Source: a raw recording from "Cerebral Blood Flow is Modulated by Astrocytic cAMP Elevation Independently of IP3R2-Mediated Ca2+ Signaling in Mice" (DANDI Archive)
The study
Astrocytes wrap the brain's blood vessels. The authors ask whether raising astrocyte cAMP changes vessel diameter, and whether this needs calcium release through the IP3 receptor IP3R2. bPAC, a bacterial enzyme that makes cAMP under blue light, was expressed in mouse cortical astrocytes by AAV.

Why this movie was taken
It is one of many recordings, not chosen for its content; IP3R2 knockouts and startle sessions serve as comparisons. Here an awake male IP3R2 wild-type mouse, 20 weeks, with bPAC is filmed over somatosensory cortex from above with a one-photon macroscope. A red astrocytic calcium indicator brightens as calcium rises; vessels are dark and single cells are not resolved. Left: fluorescence, fixed contrast. Right: smoothed change from the first 14 s (mid-grey none, white brighter, black dimmer, ±20%). Blue light is on from 14.2 to 15.2 s; the even flash then is light leak. The clip covers 0 to 89.4 s, 150 frames 0.6 s apart, each averaging 3 raw frames (5 Hz), cut from a longer recording (raw frames 255-704 of 1600). Motion and bleaching are uncorrected; movement and blood volume also alter brightness. Scale not recorded; the view may be rotated or mirrored.

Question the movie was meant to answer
Does astrocyte calcium signal or vessel appearance change after the blue-light pulse, and if so when and where?

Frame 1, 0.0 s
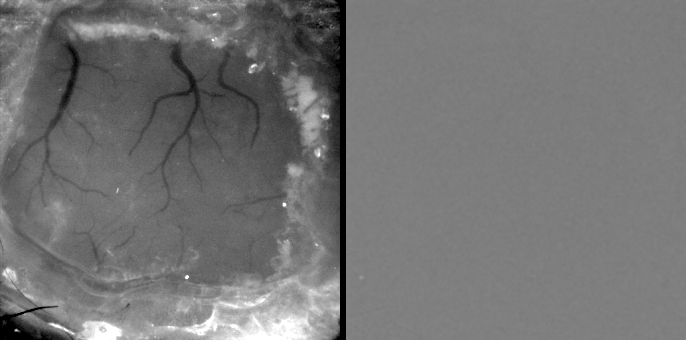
Astrocytes tile the cortex beneath this window, and their endfeet sheath the vessels, placing them between neurons and the blood supply. The red indicator reports their calcium as a pooled glow across the tissue. The pial vessels stand out dark because blood carries no indicator and haemoglobin absorbs light; three main trunks enter from one margin and branch into finer twigs across the cortex. Whether they are arteries or veins cannot be settled from this frame.

In other work, noradrenaline released during arousal raises astrocyte calcium largely through Gq receptors, IP3 and IP3R2 on the endoplasmic reticulum, while Gs-coupled receptors raise cAMP. Here bPAC bypasses the receptors: blue light should make cAMP directly inside astrocytes. The test is whether that cAMP also raises calcium, and whether the vessels widen or narrow. This wild-type mouse retains IP3R2, so that release route is available.

At present the astrocyte network is at rest. The change map is almost uniformly mid-grey over the cortex, so calcium sits close to its pre-stimulus average, with no widespread surge of the kind arousal can cause in an awake mouse. The bright tissue around the window's edge is static fluorescence, probably bone, dura or scar, and does not indicate high calcium.

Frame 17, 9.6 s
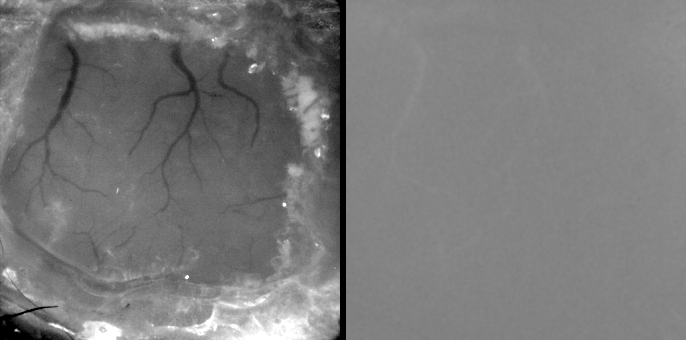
The astrocyte network stays at rest through this interval. Blue light has not yet come on, so bPAC should be inactive and nothing here can be credited to light-made cAMP. The cortex stays within about 1% of its average, so there is no calcium wave or patch of active astrocytes, and no spontaneous arousal surge.

By 9.6 s the whole view is slightly brighter, by about 1%, and the larger vessel trunks show as faint pale lines, roughly half a percent brighter than the tissue beside them. A calcium rise in endfeet could light up vessel paths, and slight narrowing or less blood would let more tissue glow through. However, the brightening also reaches tissue outside the window, while the bright strip at its edge changes less. That pattern fits a little stray light, which adds proportionally most where the image is dark, so I would not call it calcium. The trunks keep the same visible width, and similarly faint vessel traces appeared darker at 4.8 s, so small vessel-shaped fluctuations belong to this baseline.

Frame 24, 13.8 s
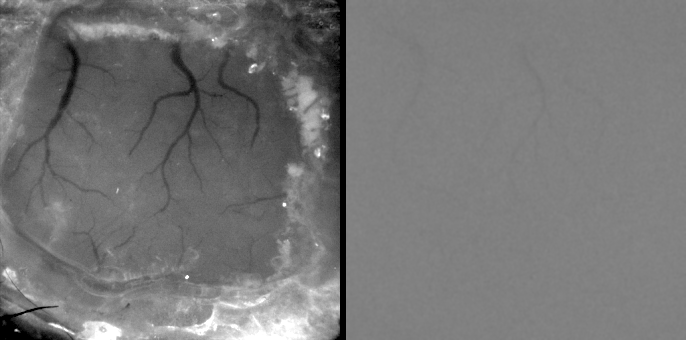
The astrocytes remain at rest up to the edge of the blue pulse, with no calcium wave or active patch anywhere in the cortex. The pale vessel traces of 9.6 s linger to 10.2 s and are nearly gone by 10.8 s, and the cortex then stays about 1% above its average, without structure, until 13.2 s. A lasting calcium rise in the endfeet is therefore unlikely.

At 13.8 s the vessel trunks and some branches become about half a percent darker than the tissue beside them. The whole view dims by less than 1%, only back to its average level, so dimmer background light alone does not explain the traces well. A brief gain in vessel blood, as in spontaneous vasomotion, is possible, but the trunks show no visible widening, and a similar darkening came and went at 4.2 to 4.8 s. Because no light-leak flash is evident yet, I would not credit this to bPAC-made cAMP. Later vessel changes must be larger or longer-lasting than these to count as a response.

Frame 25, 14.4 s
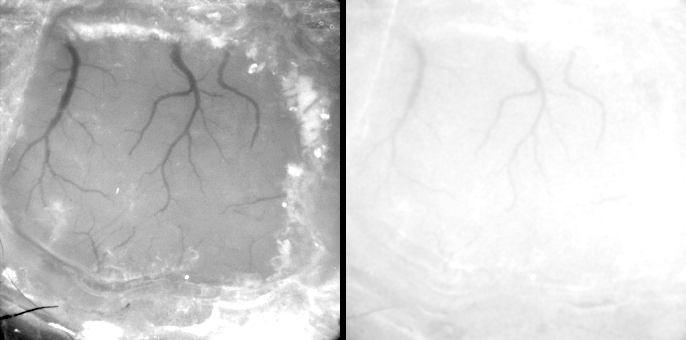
Blue light has now reached the astrocytes, so bPAC should be starting to make cAMP, although nothing here reports cAMP directly. In other work, bPAC switches on rapidly under blue light and stays active for some seconds afterwards, so cAMP probably continues to build after the pulse.

The sudden brightening is light leak rather than calcium: it appears within one frame, extends to tissue outside the window, and drives much of the change map to its +20% limit. A real calcium rise could be hidden beneath it.

Vessels look dark in the map because they brighten proportionally less than the surrounding cortex, probably because haemoglobin absorbs blue light strongly. Their width is unchanged in the fluorescence view, so this is not evidence of dilation. It also weakens my earlier stray-light reasoning, since added light need not brighten the darkest structures most; the vessel traces at 9.6 and 13.8 s remain unexplained.

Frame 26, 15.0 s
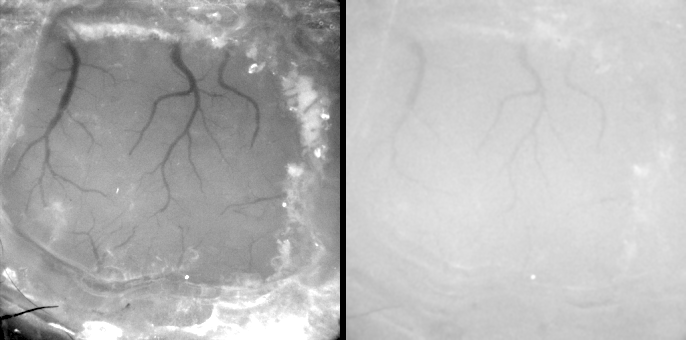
The astrocytes are probably still building up cAMP as the blue pulse ends, but no calcium or vessel response can be separated from the light yet. The whole view falls from the change map's upper limit to a still-raised level, roughly 10-15% above baseline. The fall is abrupt and includes tissue outside the window, so it is the leak fading, not calcium being cleared. This frame probably averages lit and unlit raw frames, which would explain the partial drop.

The vessels keep the same width, and their darker traces weaken along with the flash. That supports unequal leaked light over blood and cortex, rather than dilation. The brighter patches now visible sit at the window's margin, on the static bright tissue. They could have been hidden by saturation at 14.4 s, so I would not call them active astrocytes. Any real calcium rise must be judged once the light is fully off.

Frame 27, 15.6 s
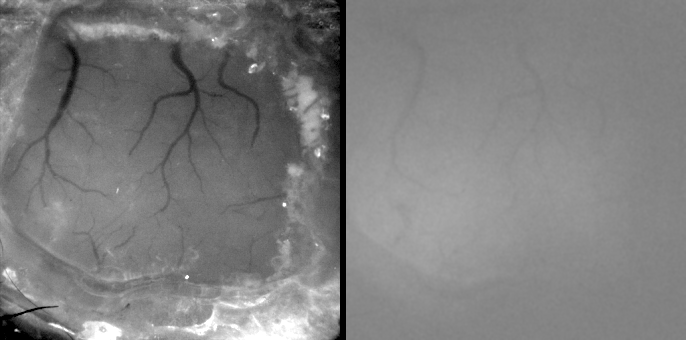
The astrocytes may be starting a calcium rise, because a signal remains that leaked light cannot easily explain. With the blue pulse over, tissue outside the window is back near baseline, but a broad area of cortex stays about 5% brighter. The glow is strongest around the finer branches far from where the trunks enter, fades gradually toward one side, and ends near the window's curved margin.

It probably comes from indicator in the astrocytes, since the vessels, which carry none, cross it as darker lines. Calcium is not the only candidate: R-GECO1, a red indicator, brightens after blue light without calcium (PMC3586699), and a jump already complete in the first dark frame suits that. A similar 5% jump follows the pulse in an IP3R2-knockout mouse of this dataset, so this first step need not involve IP3R2.

The trunks are about 0.7% darker than nearby tissue, slightly more than at any time before the pulse, while their width is unchanged to within about 2%. Unequal glow over blood and cortex, or a little extra blood, could cause this. The margin patches seen at 15.0 s vanished with the light, supporting leak there.

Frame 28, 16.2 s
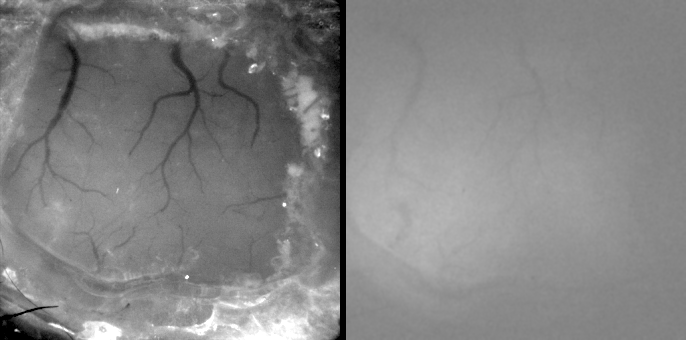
The astrocytes are possibly raising their calcium, because the cortical glow strengthens about a second after the blue pulse ended. It gains a further 2%, to nearly 7%, around the finer branches, still fading toward one side, while tissue beyond the curved margin rises only to about 1%, so that boundary is now sharper. Leaked light should not grow in darkness, and a simple decaying blue-light effect on the indicator should not either, so this added part favours calcium more than the initial jump did. One interval of growth does not settle it.

The brightening is broad and builds in place, with no travelling front. That would fit many astrocytes responding together to light-made cAMP, but an arousal surge from the mouse noticing the light could look similar. The same mouse gains about as much at this moment in another recording, whereas an IP3R2-knockout mouse gains under half a percent; one knockout is too few to assign the growth to IP3R2.

A darker patch inside the glow lies near statically bright tissue, where constant fluorescence probably dilutes the change. The vessels keep their width, and their dark traces hardly deepen as the tissue beside them brightens, so the growing glow is not the main cause of those traces; a little extra blood remains possible.

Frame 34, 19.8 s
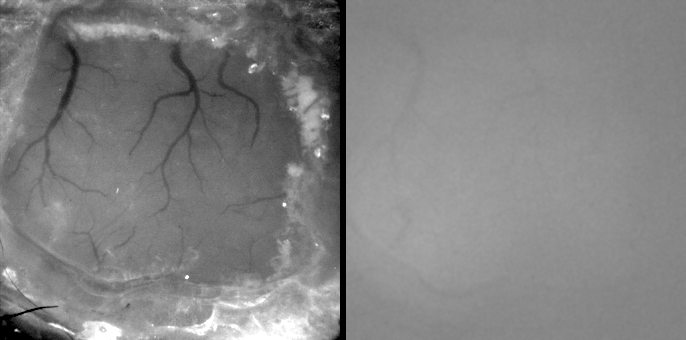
The astrocytes' signal peaks and begins to fall here, but most of it has not yet gone. The cortical glow reaches about 7.6% at 16.8 to 17.4 s, about two seconds after the pulse, then fades in place to just under 5% by 19.8 s, roughly 60% of its peak. It still ends at the curved margin and does not travel. The delayed peak further weakens leaked light.

If this is calcium, it is presumably being pumped back into stores and out of the cells while cAMP may still be high: currents through cAMP-gated channels took about 10 s to halve after a brief bPAC flash in neurons (PMC8522238). A slow blue-light effect on the indicator is not excluded, although in purified R-GECO1 such a state halves in under a second (PMC3586699), and the indicator here may differ. An IP3R2-knockout mouse of this dataset peaks near 6% and falls to a similar fraction by 19.8 s, so this time course alone is no sign of IP3R2-dependent release.

The vessels show no visible widening. Their traces stay darker than nearby cortex throughout and lighten only slightly as the glow falls, so a small gain in blood could contribute. The darker patch fades with the glow, supporting dilution by static fluorescence.

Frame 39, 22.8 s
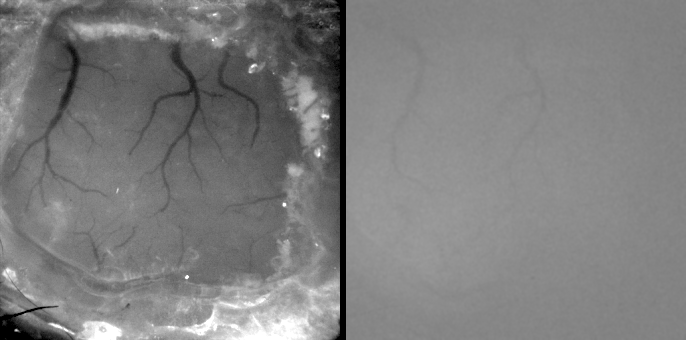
The astrocytes' signal keeps subsiding slowly. The cortical glow drops from just under 5% at 19.8 s to about 3% at 22.8 s, passing half its peak, and stays strongest around the finer branches near the curved margin. Much of the extra calcium, if that is what it was, has probably been cleared, with some still raised, perhaps because cAMP persists. A slow drift in brightness could leave part of this remainder. No second rise appears.

At 22.8 s the two larger vessel trees turn darker along trunks and branches, after being fainter at 22.2 s. Rising tissue brightness cannot account for this step, because the surrounding cortex dims slightly at the same time. It is a small fluctuation on top of a longer change: the trunks have stayed darker than the tissue beside them in every frame since the pulse, for about seven seconds, whereas before it such darkening came and went within a few seconds. More blood in these vessels would fit, and blue light alone can relax surface arterioles (PMC5290324). Their width, however, is unchanged to within about 2%, so any dilation is below what this view resolves.

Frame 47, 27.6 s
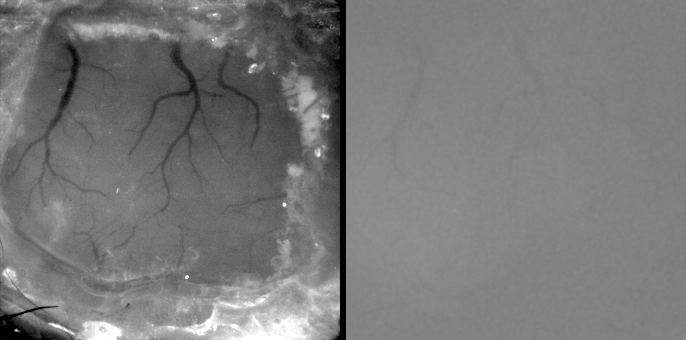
The astrocytes' slow tail is probably ending. The cortical glow rebounds by about 1% around 24.6 s, then fades until less than 2% remains at 27.6 s, with only a trace of contrast against surrounding tissue. The rebound is brief and within the flicker between frames, so I would not call it a second release. Most of the rise has therefore reversed within about 12 s of the pulse; slow drift could account for what is left.

The vessels' darkening since the pulse is also easing. The trunks stay darker than nearby cortex through 25.8 s, weaken at 26.4 to 27.0 s and darken again at 27.6 s, without visible widening. The flickers within this tend to come when the whole view dims, so background light, slight movement or pulsing blood volume probably drive them. The underlying shift lasted about ten seconds and is larger than anything before the pulse, so a small temporary gain in blood volume remains possible. It cannot be tied to cAMP, because the light itself or unequal glow over blood and cortex could also produce it.

A tiny spot among the finer branches brightens from about 23 s, peaks near 25.8 s and weakens by 27.6 s. It could be local astrocyte calcium or a shifting fluorescent speck.

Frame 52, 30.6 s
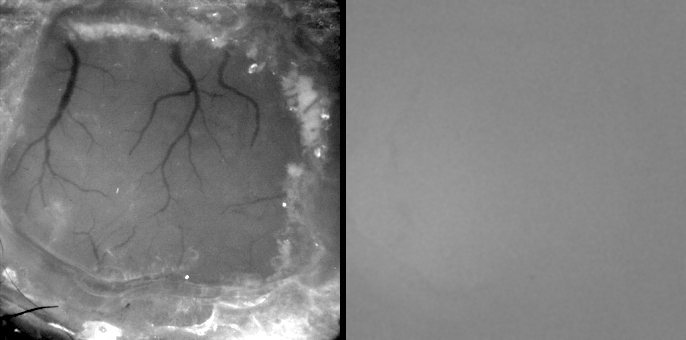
The astrocytes may be starting a second calcium rise, about 15 s after the pulse. The cortex is nearly flat at 28.8 s, then brightens by roughly a few percent through 30.0 and 30.6 s. The glow occupies the same ground as the first, strongest around the finer branches and bounded by the curved margin, and the darker patch by the statically bright tissue faintly returns. It builds over successive frames, so it looks less like flicker than the 24.6 s rebound, and my view that the response was ending may have been premature.

With blue light long off, leak or a brief effect on the indicator cannot easily explain a renewed rise. Lingering cAMP could favour further release, but spontaneous or arousal-driven activity is equally possible.

The trunks' dark traces largely vanish by 29.4 s, leaving only a faint segment of one tree afterwards, with no visible width change. Less blood could therefore contribute to the brightening, and sustained dilation finds no support.

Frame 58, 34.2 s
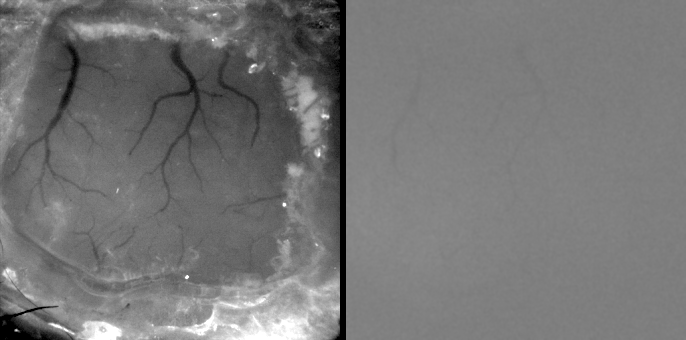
The astrocytes' possible second calcium rise does not develop. The cortical glow holds near its peak at 30.6 to 31.2 s, weakens by 31.8 s, lingers faintly near the finer branches at 33.0 s, and is almost gone by 34.2 s. It stays weaker than the first rise and fades in place without spreading. If it was calcium, it was probably a small, brief release that was soon cleared, either spontaneous or helped by residual cAMP; its size leaves slow brightness fluctuation equally plausible.

The vessel trees show no lasting response. Their dark traces return at 31.2 to 31.8 s, vanish at 33.0 to 33.6 s, and reappear at 34.2 s as the whole view dims, with no visible widening. Because they also appeared at 31.2 s while the cortex was still bright, dimming of the view cannot be the whole explanation I favoured at 27.6 s. Small swings in blood volume or slight movement probably contribute, as before the pulse.

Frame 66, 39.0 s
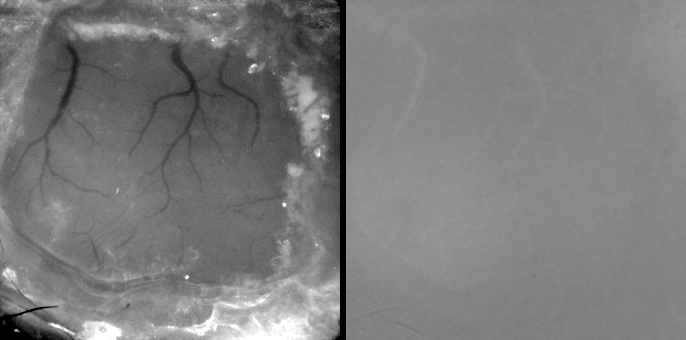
The astrocytes stay near resting calcium until about 37 s, so the small second rise leaves no sustained elevation. The faint dark vessel traces at 34.2 to 34.8 s disappear by 36.0 s, leaving the change map almost flat through 37.2 s.

From 38.4 s the view brightens by a few percent and the trunks turn pale by 39.0 s. A new calcium rise could contribute, since the cortex near the finer branches is slightly brighter, but tissue outside the window brightens too, most clearly at one corner. The pattern resembles 9.6 s, before any blue light, so it need not involve cAMP. Fine paired edges also appear at the hair-like object outside the window, suggesting the awake mouse shifted slightly. Movement, slight defocus or extra background light are therefore likelier sources.

Pale trunks could also mean less blood from slight constriction, but they keep their visible width. If movement came with arousal, a noradrenaline-driven calcium rise could follow, but none can be separated yet.

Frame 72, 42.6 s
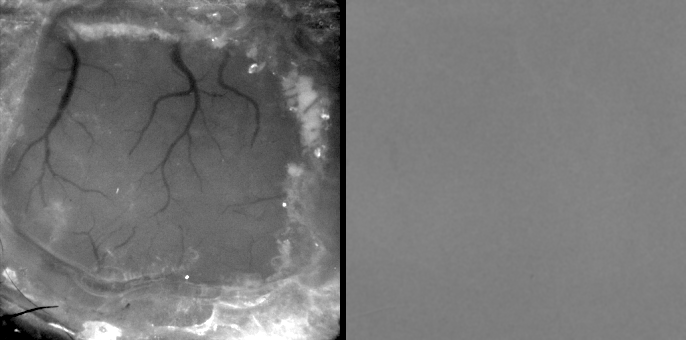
The astrocytes show no separate calcium rise here; a shared brightening of the view is the simpler reading. From 39.0 to 41.4 s the cortex near the finer branches is about 2% brighter, but the rest of the cortex rises by nearly as much, and tissue at one corner outside the window rises at least as much at first. The brightening therefore lacks the focus around the finer branches that marked the first response and the weaker glow at 30.6 s. The darker patch by the statically bright tissue fits any light added evenly over the view, because it is proportionally smallest there.

The paired edges at the hair and the pale line along the curved margin are strongest at 39.6 to 40.2 s and faint by 41.4 s, so the mouse shifted slightly and then settled back. The movement may have brought arousal, and a small calcium release could hide in the shared brightening, but nothing separates it. The view then darkens within about 1.2 s, leaving the map nearly flat at 42.6 s.

The trunks stay pale for about three seconds, clearest at 41.4 s, then fade along with the brightening. Briefly reduced blood volume would fit, but their width does not change, so I would not call it constriction, and the timing gives no specific link to cAMP.

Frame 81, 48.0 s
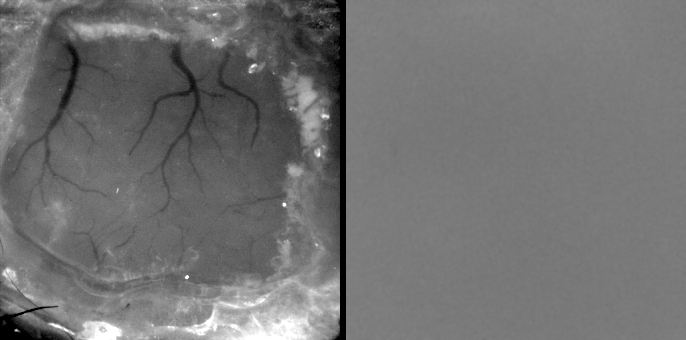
The astrocytes stay near resting calcium, about 30 s after the pulse, and neither the first rise nor the possible smaller ones has left a sustained elevation. The change map is almost flat at 43.2 s, then the cortex drifts a percent or two darker by 48.0 s, with no active patch or wave. Calcium slightly below its baseline is possible, but bleaching, a little more blood or dimmer background light would look the same, and a drift this small cannot separate them.

The two larger vessel trees darken faintly at 44.4 s, about three seconds after their pale phase, and are nearly blank again by 45.6 s apart from a short segment of one tree. This swing from pale to dark would suit blood volume falling and then recovering, as in spontaneous vasomotion or after a movement, though slight movement itself remains possible. The vessels keep their visible width, so lasting dilation or constriction still finds no support.

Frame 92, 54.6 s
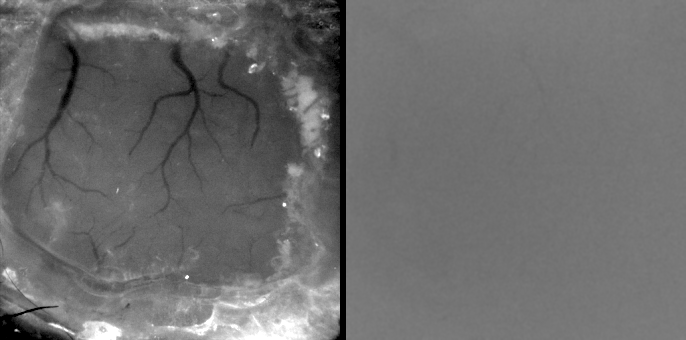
The astrocytes stay near resting calcium, about 40 s after the pulse. The cortex shows no patch or wave, and the area around the finer branches that glowed in the first response does not brighten above its surroundings. By 54.6 s the cortex is about 2 to 2.5% below baseline and the tissue outside the window about 1%, continuing the drift seen at 48.0 s, which bleaching could explain as well as lower calcium.

The vessels go through another small swing. The trunks turn faintly pale at 51.6 to 52.2 s, are blank by 53.4 s, and short segments are slightly dark at 54.6 s, all without visible change in width. This pale phase comes with no distinct cortical glow, so the vessel fluctuation does not need a detectable astrocyte calcium rise. Spontaneous swings in blood volume would fit, but the whole view brightens and dims slightly alongside, so background light or slight movement remains possible. The swing is no larger than those before the pulse, and gives no sign of a late cAMP effect on the vessels.

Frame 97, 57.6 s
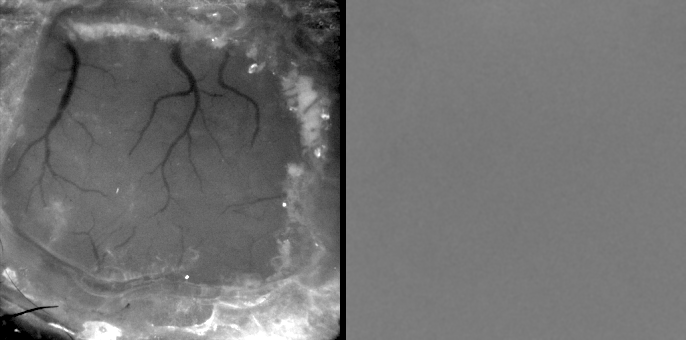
The astrocytes remain near resting calcium, a little over 40 s after the pulse. The cortex shows no patch, wave or glow around the finer branches. Its brightness rises and falls by only about a percent together with the rest of the view, a flicker shared by tissue outside the window and so unlikely to be calcium. The slight brightening by 57.6 s also shows that the dimness at 54.6 s was partly this flicker, rather than a steady loss from bleaching or falling calcium.

One trunk turns very faintly pale at 55.8 s, a short segment is slightly dark at 57.0 s, and both traces are essentially gone by 57.6 s, with no visible change in width. Such brief reversals are too small and short to count as a vessel response. If bPAC-made cAMP still lingers, which nothing here reports, it is not sustaining a detectable change in calcium or vessel calibre at this resolution.

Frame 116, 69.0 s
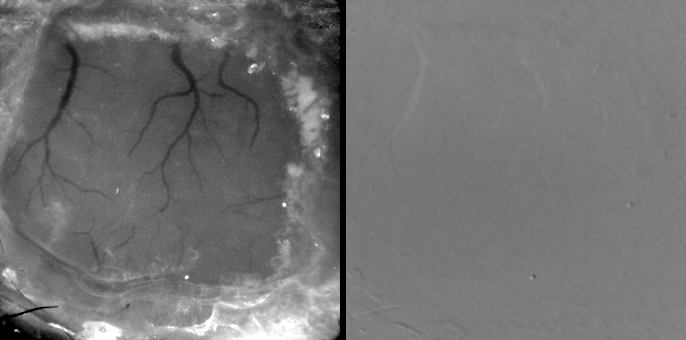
The astrocytes stay near resting calcium about 50 s after the pulse, while the mouse probably shifts slightly beneath the microscope. The cortex dims by about a percent around 61.2 s, then partly recovers, but no glow builds around the finer branches.

A faint edge appears at the hair outside the window at 63.6 s, just before the trunks turn pale at 64.2 to 64.8 s. By 66.6 to 67.2 s paired light and dark edges mark the hair, bright specks and some fine branches, and they persist at 69.0 s. Structures inside and outside the window move together by a very small amount and do not quickly return.

The larger trunks are pale across much of their width, so displacement alone may not explain them. Slight defocus or less blood could contribute, but visible narrowing is absent, and nothing ties this late change to cAMP. As with the smaller shift at 39.0 s, pale trunks and a slightly brighter view accompany the displacement without a distinct cortical glow, so a small movement need not produce a detectable calcium rise.

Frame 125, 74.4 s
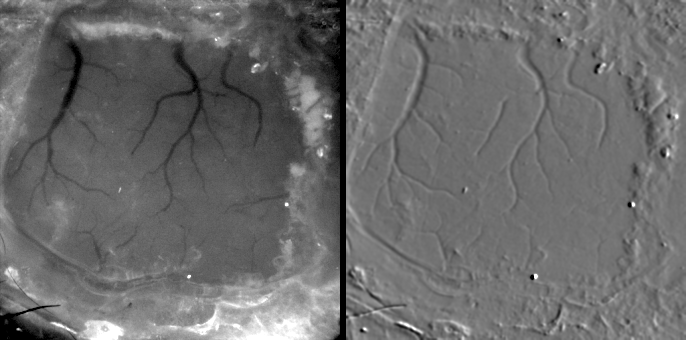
The mouse probably moves more strongly here, shifting the brain and skull together relative to the microscope, while its astrocytes stay near resting calcium. The small displacement of 69.0 s still holds at 69.6 and 70.2 s. By 70.8 to 71.4 s vessels, window margin, hair and bright specks have jumped roughly ten times further, by just under 1% of the field's width, and gain paired light and dark edges with the same orientation. They stay there through 74.4 s, as expected if the animal settled into a new posture.

The vessels show no dilation or constriction that can be separated from this: each light edge has a dark partner, and once the displacement is allowed for their widths lie within about 5% of baseline, a difference that blurring could produce. In other work, movement with arousal often raises astrocyte calcium within seconds, but no glow builds around the finer branches. Either arousal was weak, or any release was too small to detect. Nearly a minute after the pulse, nothing points to cAMP.

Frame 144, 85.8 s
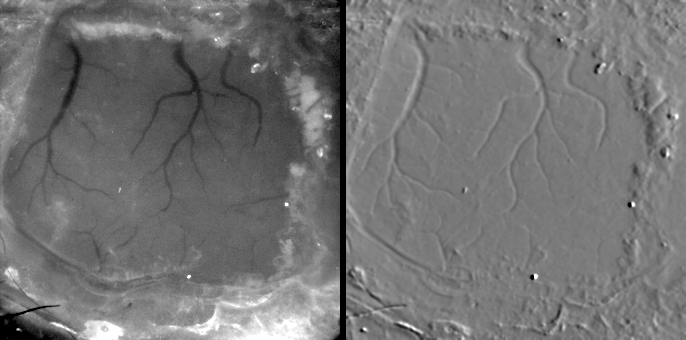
The astrocytes stay near resting calcium to about 70 s after the pulse. No glow builds around the finer branches, and the slight brightening of the whole view by 85.8 s is no larger than its usual flicker.

The mouse probably holds its shifted posture until 82.8 s, returns close to its original position from 83.4 to 84.6 s, then shifts back by 85.8 s. The bright specks move with the vessels, and the paired edges almost vanish before reappearing in the same orientation, so brain and skull move together and the edges come from displacement.

That brief realignment gives a cleaner view of the physiology. The vessels leave only faint edges and, at 84.6 s, slightly pale trunks about half a percent brighter than nearby tissue, no stronger than those before the pulse, and the cortex is about 2% below baseline, as slow bleaching could leave it. The vessels therefore show no lasting change in calibre at this resolution, and any cAMP still present is not sustaining a detectable calcium rise. The switch in posture also brings no visible calcium surge.

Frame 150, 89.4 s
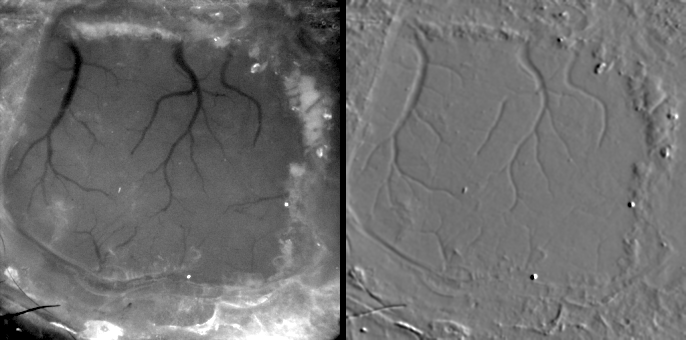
The astrocytes stay near resting calcium to the end of the clip, about 74 s after the pulse. No glow builds around the finer branches, and the whole view dims by only about a percent by 89.4 s, within its usual flicker. The mouse appears to hold its shifted posture: vessels, specks and hair keep paired edges in the same orientation. The dark partners along the trunks look slightly stronger at 89.4 s, but the vessels keep their visible width, so this is not dilation.

Over the whole clip, the cortical change that clearly exceeds flicker is the brightening that peaked near 7.6% about two seconds after the pulse, took about five more seconds to halve and was mostly gone by about 12 s after the pulse, with a weaker return on the same ground near 30.6 s. It may be astrocyte calcium released in response to bPAC-made cAMP, though arousal or a blue-light effect on the indicator remains possible, and an IP3R2-knockout mouse of this dataset shows a similar glow. The vessels darkened slightly against the cortex for about ten seconds after the pulse without widening; no lasting vessel response is visible, but changes too small for this resolution could be missed. IP3R2's role needs more knockout animals.

